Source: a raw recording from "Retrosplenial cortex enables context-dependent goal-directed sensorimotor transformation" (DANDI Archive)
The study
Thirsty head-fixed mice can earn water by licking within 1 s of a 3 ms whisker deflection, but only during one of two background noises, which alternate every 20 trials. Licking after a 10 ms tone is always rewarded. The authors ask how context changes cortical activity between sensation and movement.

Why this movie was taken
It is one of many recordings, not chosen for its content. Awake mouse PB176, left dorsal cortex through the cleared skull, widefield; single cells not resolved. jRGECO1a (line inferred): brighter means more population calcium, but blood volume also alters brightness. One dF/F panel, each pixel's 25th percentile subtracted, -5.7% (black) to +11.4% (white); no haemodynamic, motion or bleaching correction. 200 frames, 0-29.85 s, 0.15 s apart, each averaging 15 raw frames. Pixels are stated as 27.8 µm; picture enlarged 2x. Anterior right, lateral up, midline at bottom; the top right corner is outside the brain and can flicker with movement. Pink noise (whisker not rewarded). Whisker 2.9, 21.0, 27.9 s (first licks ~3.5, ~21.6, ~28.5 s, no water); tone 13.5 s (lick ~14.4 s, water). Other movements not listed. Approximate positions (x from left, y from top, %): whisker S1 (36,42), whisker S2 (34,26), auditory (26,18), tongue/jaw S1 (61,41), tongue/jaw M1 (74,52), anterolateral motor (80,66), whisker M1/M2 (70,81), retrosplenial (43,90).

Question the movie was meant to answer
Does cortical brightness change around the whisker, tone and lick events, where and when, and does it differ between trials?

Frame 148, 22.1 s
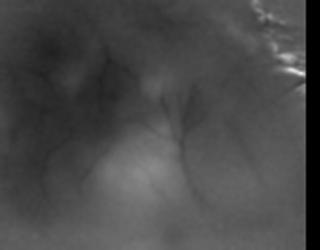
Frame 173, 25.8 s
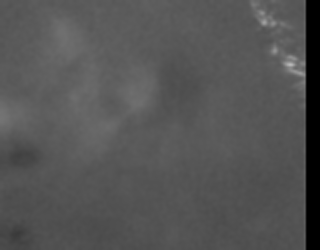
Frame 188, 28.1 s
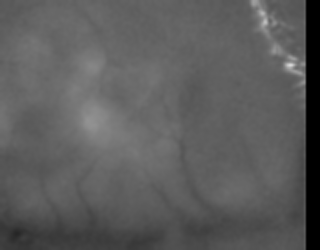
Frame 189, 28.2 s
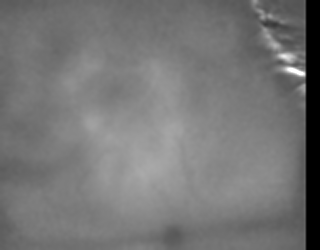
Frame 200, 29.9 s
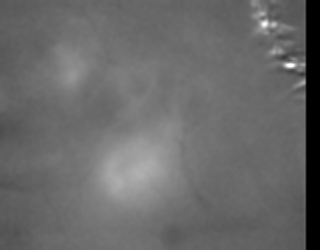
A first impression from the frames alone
The spreading posterior dark wave becomes a crescent, with recovery behind its front, then flips to bright. Seen: a compact dark spot (25.5-25.8 s) is, by 26.4 s, an arc curving around a lighter core that opens toward the posterior edge. By 27.2 s the same territory is the brightest in the hemisphere; the earlier notes put the rebound at almost 7% in one step (26.6-26.7 s). The outside edge stays calm until after the flip. Inference: a crescent with recovery behind it looks like a travelling front of reduced firing, not an area switching off together. It could be a local down state with a synchronous up transition, or travelling inhibition in awake visual cortex. The notes describe growth and rebound but not the arc. Blood does not plausibly reverse this fast, and this pre-stimulus state could shape the third whisker trial.

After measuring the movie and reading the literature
Posterior cortex dims unevenly, leaving a brief crescent
In an awake mouse, a patch at the back of the cortex dimmed, its centre partly recovered for one 0.15 s frame leaving a dark crescent, the whole patch went dark again, and one frame later it turned bright; similar brief crescents are visible in two other mice, but neither a travelling front nor a regular rhythm is demonstrated.

Two limits come first. The test for a rhythm came out against it, and the test for a travelling front needs the 100 Hz raw frames, which were not available.

At the back of the hemisphere, in what is probably visual cortex, population calcium dipped several times between 24.9 and 26.6 s with no listed stimulus. The first reader saw a dark spot become a crescent with recovery behind its front, then flip to bright. The crescent is real: at 26.4 s the core is at -0.4% and the rim at -1.4 to -2.4%. But it lasts one frame. The frame before was dark throughout (core -1.9%); the frame after was dark throughout and deeper (core -3.0%, rim -3.5%), reaching retrosplenial cortex. Only then did the patch jump to +3.3% in the core, and the rise has the shape of the filled patch. The crescent is a partial recovery between two dips, not the leading edge of the flip. A single outward front does not predict the second dip, although the core did darken before the rim and the anterior edge advanced for three frames.

Frame loss, image shift and the display baseline do not explain it. Averaging 15 raw frames could still have shaped it: anything faster than about 3.3 Hz is aliased, and a moving edge or a quick flicker of the core could both average to an arc. The order of core and rim is therefore only suggestive.

A search for filled patch, partial recovery and refill left 6 hits in 4 of 5 calcium movies. All 3 hits in the tdTomato movie, and one in PB187, were the black image margin. Simple fast dips were not specific: the control gave 3 bouts. By eye, crescents open to the posterior edge appear in 3 of 4 calcium mice (PB176, PB173, PB187). The immediate flip followed 1 of the 6.

The best reading, inferred, is a brief local pause in posterior cortex that recovers unevenly and ends in a synchronous active phase. I first took it for a bout of 3-5 Hz rhythm, which voltage imaging has shown in visual and retrosplenial cortex of awake mice (PMC12894671). That is not shown here: alternation before the flip does not exceed surrogates (p = 0.20; run length p = 0.22), though a 5 Hz rhythm would be largely hidden. The source paper uses trial averages and zero-lag correlations and, in the passages searched, does not describe such events. What might be new is only the order of recovery inside the patch, and that is unproven. No cause, cell type or effect on the next trial was tested.

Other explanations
1. Cycles of a 3-5 Hz rhythm (a special case of the above): about 25%. For: place and partner area match published bouts; repeated dips. Against: surrogate tests above; no whole-clip power near 3 Hz (0.6%). The excess of second differences including the flip (4.13, p < 0.002) is mostly the flip itself, and anterior cortex passes that test too.
2. A single outward front of reduced firing with recovery behind it (reader's reading): about 12%, counted apart. For: anterior edge below -1.2% at x = 11, 17, 38 in f174-176; core dark before rim. Against: edge stays at 38 in f177; core darkens again; core and rim changes correlate 0.89 at zero lag.
3. Blood, movement, frame loss, stray light: about 5%. Against: speed, locality, no shift, continuous anterior cortex, no real control hit. For: vessel patterns and slow darkening are strong elsewhere in these movies, and the control is one mouse.
4. Travelling inhibition: untestable here.
The headline 60% covers a local pause with or without rhythm; the rhythm's 25% lies within it. The remainder is undecided.

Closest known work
PMC12894671 (opened, passages), the nearest: voltage imaging in awake mice; spontaneous and evoked 5-Hz bouts in V1 with retrosplenial cortex about 18 ms later; each evoked cycle is depolarisation then hyperpolarisation of the whole V1 population. Same: place, partner area, awake, strong whole-area off phase. Differs: voltage, rhythm shown there and not here, no crescent in the passages read. Left as new: only the uneven core/rim timing in calcium.
PMC8018737 (opened, passages): visually evoked 5-Hz oscillations in V1 cells; cites Einstein et al. 2017 (not opened) for 3-5 Hz oscillations.
PMC9376099 (opened, passages): visually evoked 3-6 Hz waves across the mouse hemisphere.
PMC9722264 (search opening only): slow-wave-like states with silent periods.
PMC4686423 (search opening only): local slow waves induced from the thalamic reticular nucleus.

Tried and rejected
Came out against my first reading (a 3-5 Hz bout): alternation and surrogate tests, whole-clip spectrum; I lowered it from 60% to 25%. Rejected: splice or frame loss at the flip; motion. Unreliable detectors: solidity (control margin), local dark patch (fires in control and did not flag f177 or PB173 f113 as concave), fixed crescent template (36 hits here, mostly slow post-reward darkening, misses PB173 f113). A fast-dip detector gave 2 bouts here, 8, 7, 5 and 6 in the calcium movies and 3 in the control, so fast dips alone do not separate calcium from control. The fill/partial recovery/refill detector finds f177 and PB173 f113; its 3 control hits were margin artefacts on inspection. Not run: arrival time in raw 100 Hz frames, pupil, movement, electrodes, more control mice, effect on the third whisker trial.

